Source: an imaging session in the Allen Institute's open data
# Visual cortex cells that fire on a blank screen and fall quiet for gratings

Drifting stripes are the classic way to excite the visual cortex. In this mouse they mostly quietened it. Half of the clearly active excitatory cells in the upper layers fired while the screen was plain grey and lost most of that firing when a grating appeared. Three quarters of the gratings left the population less active than the blank screen did.

The firing on grey had structure. It more than doubled when the pupil widened, and in a quarter of the cells it depended partly on where the eye was pointing. One cell stayed almost silent for minutes on end and came alive when the eye rested far to one side. The grey screen, usually treated as a baseline, supported its own pattern of activity, which most gratings replaced with a sparser one.

## The circuit and the experiment

Layer 2/3 of primary visual cortex (V1) receives visual signals from layer 4 and sends its output to higher visual areas. Its excitatory cells also receive feedback from those areas, signals about arousal and movement, and strong local inhibition. The mouse, a 103-day-old female, made the calcium indicator GCaMP6f in Cux2 cells, the excitatory neurons of the upper layers.

A two-photon microscope followed four sites in V1 for 68 minutes, at about 9.5 frames per second. Each site had an upper plane at 130–150 µm and a lower one at 248–268 µm. Of 321 outlined objects, 149 were cell-sized, distinct, clear of the image border and showed unmistakable calcium transients. They are the cells described here. An "event" is an abrupt rise in fluorescence, probably a burst of spikes. "Activity" is firing inferred from the whole trace, including smaller rises.

The head-fixed mouse had no task and sat still for 93% of the time. It first saw ten minutes of small flashed patches. Then came 100 large gratings at 80% contrast, each shown 15 times: four drift directions, five stripe widths and five temporal frequencies, the rate at which stripes pass a point. Each lasted one second and was followed by 1.25 seconds of grey. The stimulus sizes and the grey background are assumed from standard practice. Stimulus-specific responses began within about one frame of the logged onsets, so the alternation described below is not a timing error.

The patches revealed receptive fields in only about 20 cells. Two sites responded best at opposite limits of the mapped region, 40° to the side of the screen's centre, and so probably looked towards the margins of the display. A third peaked nearer the centre, and the fourth had a diffuse map.

## Gratings suppress half of the cells

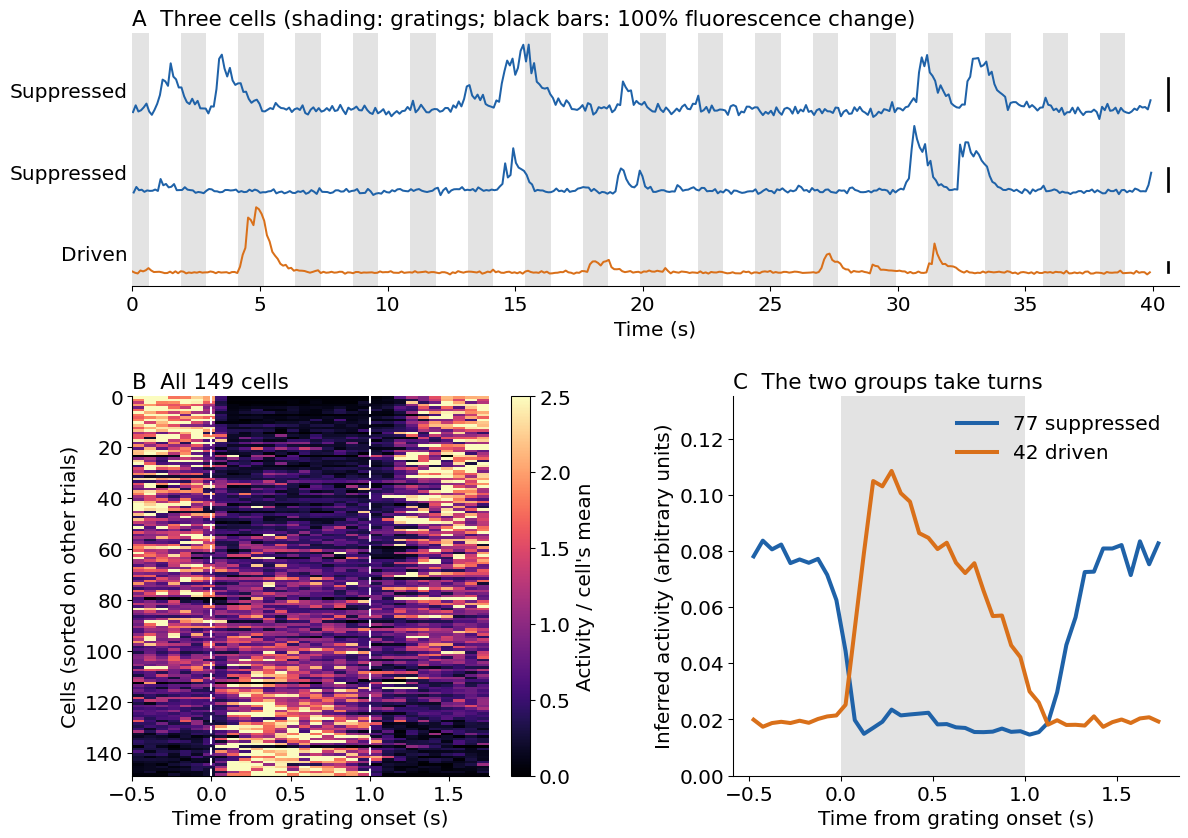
Averaged over all gratings, 77 cells (52%) were significantly less active than on grey, and 42 (28%) were more active. I call these suppressed and driven cells. Suppressed cells fell from 2.1 events per minute of grey to 0.37 per minute of grating. Driven cells did the reverse, rising from 0.30 to 1.9. The figure shows a busy stretch from three cells, then the whole population. A cell's balance between grating and grey was stable, correlating at 0.93 between the first and second halves of the gratings.

Suppression was complete within about 0.1 seconds, at least as early as the driven cells reached their peak. It held for the whole second. (The dip just before onset in the figure comes from how firing is inferred.) After the grating vanished, the group needed about 0.2 seconds to recover halfway and 0.4 seconds to recover fully.

For most suppressed cells, firing on grey was not simply a rebound. About one in six did overshoot just after the grating and then fade, but the rest held steady or climbed through the gap. The group produced 2.1 events per minute during the small patches, before any large grating had appeared. In the single minute after the last grating it reached 3.7 while the mouse was still, against 2.4 in gaps with a similar pupil size.

The drop was visible in the uncorrected fluorescence of 72 of the 77 cells, so it was not created by subtracting the glow of surrounding tissue. It persisted in stillness and in movement. Gratings narrowed the pupil by about 5%, but the coarsest, fastest ones did not narrow it and still cut these cells' activity by 88%.

The exact proportion does depend on how one counts. Plain fluorescence gives 63 suppressed and 49 driven cells. Among the 172 excluded outlines, most of them faint, decreases and increases were about equally common. Suppression dominates among cells with visible transients, and need not dominate among all neurons. Nor did it dominate everywhere. Gratings cut total activity to 0.5–0.7 of its grey level at three sites, but raised it 1.4-fold at the fourth.

Even so, this much suppression is unexpected. Millman and colleagues (2020) found that high-contrast gratings often suppress VIP interneurons but rarely push Cux2 cells below baseline. They did find that many layer 2/3 cells prefer low contrast. The probable mechanism here is inhibition recruited by a large, strong stimulus. Somatostatin interneurons pool activity over wide regions and suppress layer 2/3 cells as a stimulus grows (Adesnik and colleagues, 2012). Given the speed of the drop, fast feedforward inhibition or a loss of excitatory input may begin it. No interneurons were identified in this recording.

## Slow gratings excite a few cells each, and fast gratings quieten the population

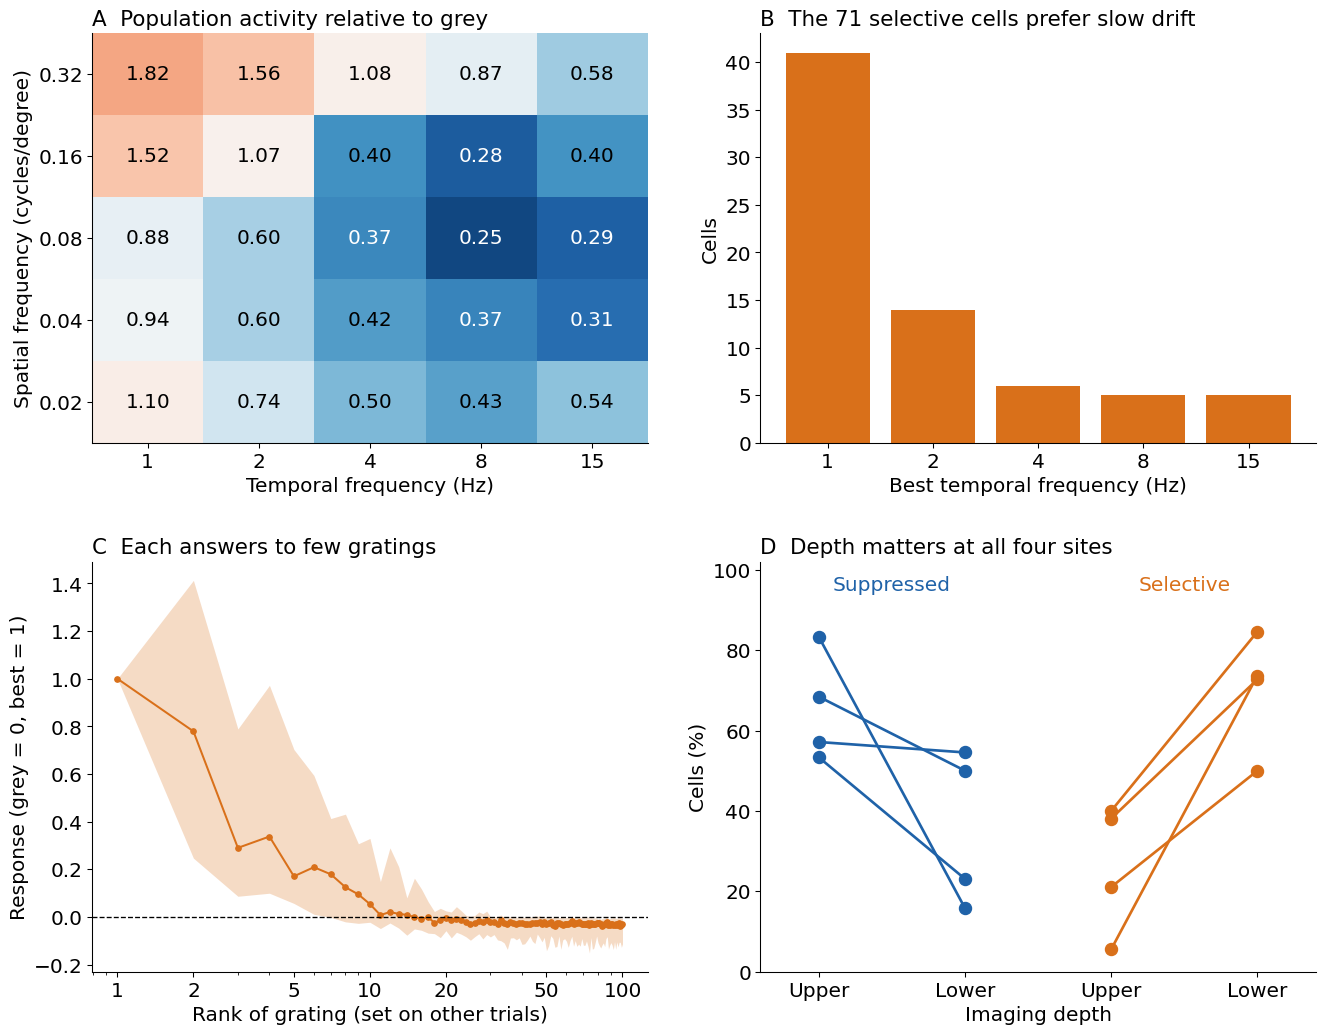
The balance depended on temporal frequency. At 1 Hz, total activity was 1.25 times its level on grey. It fell to 0.92 at 2 Hz, 0.56 at 4 Hz and 0.42 at 15 Hz. The extremes were fine stripes at 1 Hz, which raised activity to 1.82 times grey, and medium stripes at 8 Hz, which cut it to a quarter. In all, 74 of the 100 gratings lowered it. The surrounding mesh of axons and dendrites likewise brightened for slow gratings and dimmed for fast ones at every site.

Seventy-one cells were selective, meaning that particular gratings excited them on trials not used to pick those gratings. Of these, 41 preferred 1 Hz, the slowest rate offered, and only 10 preferred 8 or 15 Hz. Preferred stripe widths spanned the whole range. The typical selective cell gave more than half of its best response to only two to four of the 100 gratings, depending on the estimate. By its tenth-best grating it was essentially back at its grey level.

Selectivity and suppression could share a cell. Fourteen suppressed cells had a favourite grating, which raised their activity to a median of six times the grey level. Such cells are best described as narrowly tuned, with nearly everything outside that tuning pushing them down.

These few responses carried considerable information. A single second of population activity identified the grating, out of 100, on 39% of held-out trials. Accuracy was 59% at 1 Hz and 25–29% at the two fastest rates.

A likely explanation is that excitation is narrowly tuned and favours slow change, while inhibition is broad and keeps up with fast change. Fast gratings would then deliver the inhibition with little of the excitation. This may partly explain the difference from Millman's study, which used 1 Hz gratings. Their stripe width and rate left the population here almost unchanged, at 0.94 of grey. It cannot be the whole explanation, because that same grating still reduced the suppressed cells' activity by 70%.

## Selective cells lie deeper than suppressed cells

Little more than 100 µm of depth changed the mixture. In the upper planes, 19 of 73 cells (26%) were selective and 48 (66%) were suppressed. In the lower planes, 52 of 76 (68%) were selective and 29 (38%) were suppressed.

Selective cells were commoner in the lower plane at all four sites, as the last panel above shows. The gradient in suppression was less regular. It ran from 83% to 16% at one site and was practically absent at another. Weak signals do not explain the scarcity of selective cells near the surface. Among the cells with the clearest transients, 3 of 25 upper cells and 22 of 33 lower cells were selective.

The lower planes lie close to layer 4 and probably receive more of its direct visual drive. Upper cells may depend more on feedback and arousal-related input arriving in layer 1, which could keep them firing without a grating. That is an inference from known anatomy. Four sites in one animal cannot establish a general rule.

## On a blank screen, some cells' firing depends on eye position

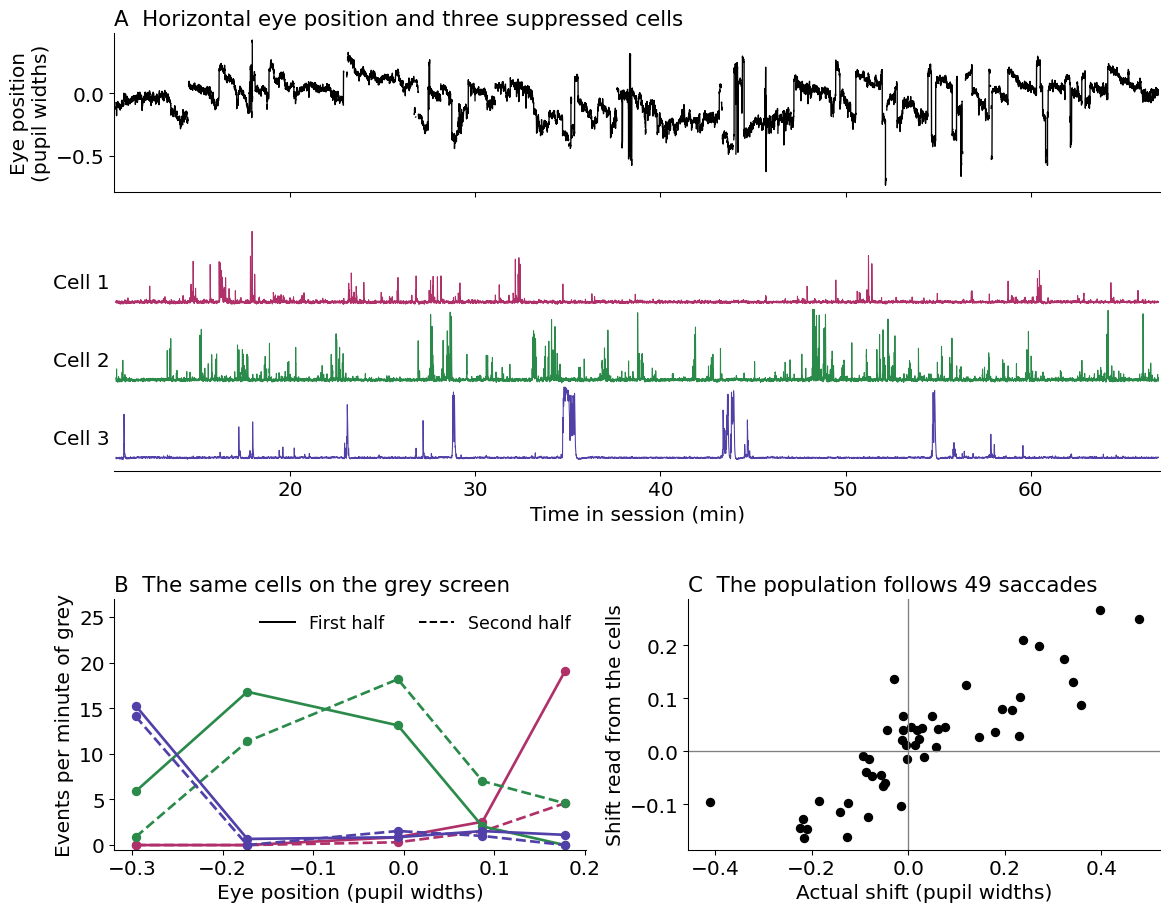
The eye drifted slowly and made occasional rapid shifts, or saccades, a median of 14 seconds apart. Its usual horizontal range was about half the width of the resting pupil. In 36 cells (24%), eye position predicted activity on grey in held-out stretches of the session. This was over and above pupil size, wheel movement, elapsed time and time since the last saccade. Of these cells, 24 were suppressed by gratings and 9 were driven.

The figure shows three of the clearest, all from one site. The third produced about 15 events per minute of grey with the eye well to one side, and 0.3–1.3 elsewhere. That firing came mostly in four episodes, and was weak during brief excursions even further out. The first preferred the opposite side, less strongly late in the session, and the second preferred the middle. Across the 36 cells, 14 favoured one side, 16 the other and 6 the centre. The median cell was three times as active at its best position as at its worst, with those positions chosen in one half of the data and tested in the other.

Individual cells were poor gauges, because they fired so rarely. Eye position explained a median of only 1% of their variation from gap to gap, and at most 16%. Together they did much better. Less than a second of activity on grey predicted eye position with a correlation of 0.56, whereas time-shifted controls never exceeded 0.16. Activity during gratings managed only 0.31. Across 49 isolated rapid eye movements, the position read from the cells changed in step with the eye's net shift, with a correlation of 0.86.

Movement of the brain is unlikely to be the main cause. Outlines without transients predicted eye position only weakly, at about 0.2, whereas the cells' abrupt events alone reached 0.5. Nor could a single arousal signal easily make neighbouring cells prefer opposite sides.

Mouse V1 is known to receive a non-visual signal about saccades from the pulvinar nucleus of the thalamus (Miura and Scanziani, 2022). The effect here lasted for tens of seconds, and might reflect a sustained internal signal of eye position. My preferred guess is simpler: these cells were seeing something. A grey monitor has edges, and the apparatus around it has contours. A small turn of the eye could bring a stationary edge into a receptive field near the margin of the display and hold it there. A high-contrast grating nearby would then suppress that response.

The peripheral receptive fields at two sites and the preference for slow stimuli both fit this guess. Against it, cells sensitive to eye position occurred at all four sites, and their frequency did not differ significantly between sites. A more centrally directed site also had many suppressed cells, 18 of 37, while the one site that gratings excited overall was peripheral. A recording in darkness would separate the two explanations.

## A widening pupil boosts suppressed cells, while movement boosts both groups

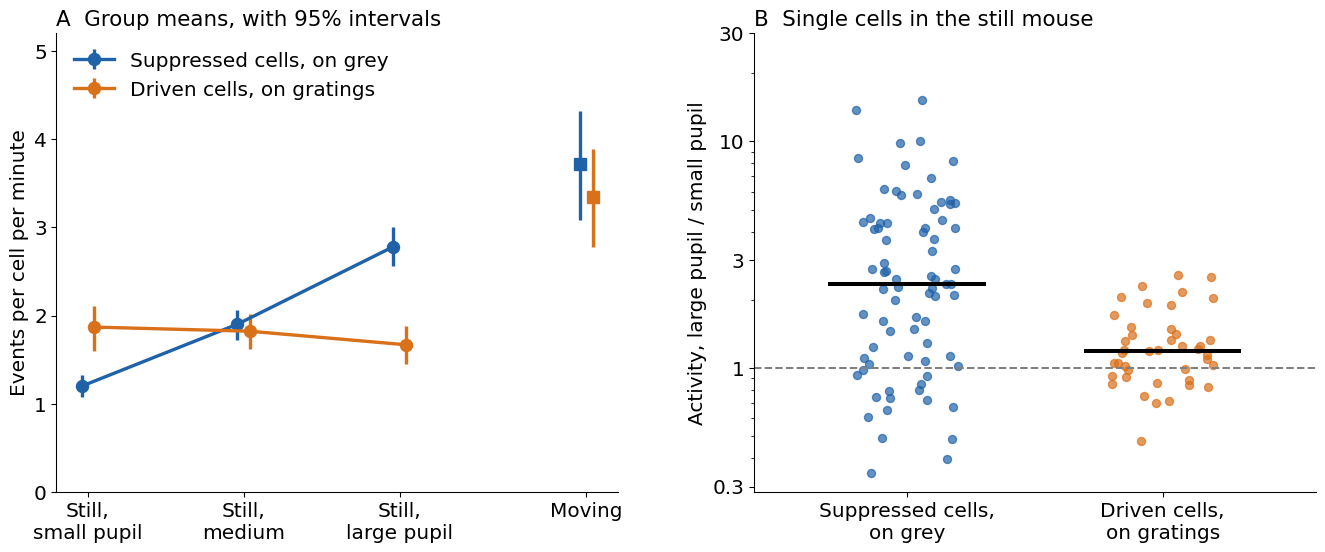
Even when the mouse sat still, its pupil was 27% wider in the top third of trials than in the bottom third. Over that range, the suppressed cells' event rate on grey rose from 1.2 to 2.8 per minute. The median cell's activity grew 2.4-fold, with 44 of the 77 cells rising significantly and 2 falling.

Responses to gratings barely followed. Driven cells produced 1.9 events per minute with a small pupil and 1.7 with a large one, although their median activity rose a modest 1.2-fold. They gained just as little on grey, so the boost belonged mainly to the suppressed cells. The contrast survived allowance for slow drift, for the preceding grating's effect on the pupil and for the eyelids, which often narrowed when the pupil was small. A more alert mouse therefore had a cortex that gratings suppressed more visibly, because there was more activity to remove.

Movement acted more broadly. The mouse had just one real run, lasting about 80 seconds during the patches, and otherwise rocked the wheel in brief bouts. During the grating period, those bouts raised the median suppressed cell's activity 1.8-fold and the median driven cell's 2.1-fold. Of all 149 cells, 66 rose significantly and 11 fell, where chance would give about four of each. The run, with the other movement during the patches, gave a similar 1.8-fold rise. However, a cell's gain in one setting only weakly predicted its gain in the other, with a rank correlation of 0.26. With so little running, and with the eye shifting during bouts, these gains should not be read as fixed traits of the cells.

Disinhibition could account for the pupil effect. In the established circuit, VIP interneurons become active with arousal and restrain somatostatin cells. Because high-contrast gratings suppress VIP cells, this route should work best on grey and close during the stimulus. Movement presumably adds a further drive. A wider pupil also admits more light, which could strengthen a response to a stationary edge, so part of the effect may be optical.

## Events are rare, and on grey they come in spells

The median cell produced 0.8 events per minute. A typical event slightly more than doubled its fluorescence and decayed halfway in about 0.2 seconds. The busiest tenth of the cells supplied 34% of all events. The average grating drew an event from only about two of the 149 cells, compared with about three for a second of grey. On about a quarter of presentations, no cell produced one. Isolated spikes mostly escape this count, so true firing is less sparse.

Suppressed cells had active spells that outlasted the interruptions. After an event in one grey gap, a cell had a 24% chance of another in the next gap, against 10% expected from each cell's own rate. The chance was still 15% about eleven seconds later and returned to baseline within two minutes. Driven cells showed less persistence from one grating to the next, 11% against 7%. Slowly changing eye position and arousal probably help set which cells are ready to fire, and a grating masks that readiness without erasing it.

The spells were largely private to each cell. Pairs of suppressed cells had a median correlation of only 0.02 on grey, and no more than 10 cells ever began events within the same third of a second. This matters because some mice carrying this indicator transgene develop widespread epileptiform discharges (Steinmetz and colleagues, 2017). No such population bursts appeared here.

## Few active cells ignore the screen

Seventy cells, nearly half, showed no reliable excitation by gratings or patches. A survey that looked only for increases would call them unresponsive. Yet 57 of them were suppressed by gratings, and so were under firm visual control.

That leaves 13 cells (9%) with no clear response of either sign. They were quieter than the rest, at a median of 0.4 events per minute against 0.8, and only one followed eye position. Their apparent indifference probably reflects too few events and too few kinds of stimulus. The gratings never drifted in the four opposite directions, for example. Truly silent neurons are largely invisible to this method and could be numerous.

In this one session, then, almost every active cell was affected by the screen, most often by being turned down. What remains open is the source of the firing that the gratings interrupted. Its dependence on eye position suggests that some of what passes for spontaneous activity may be a response to the stationary world around the stimulus.

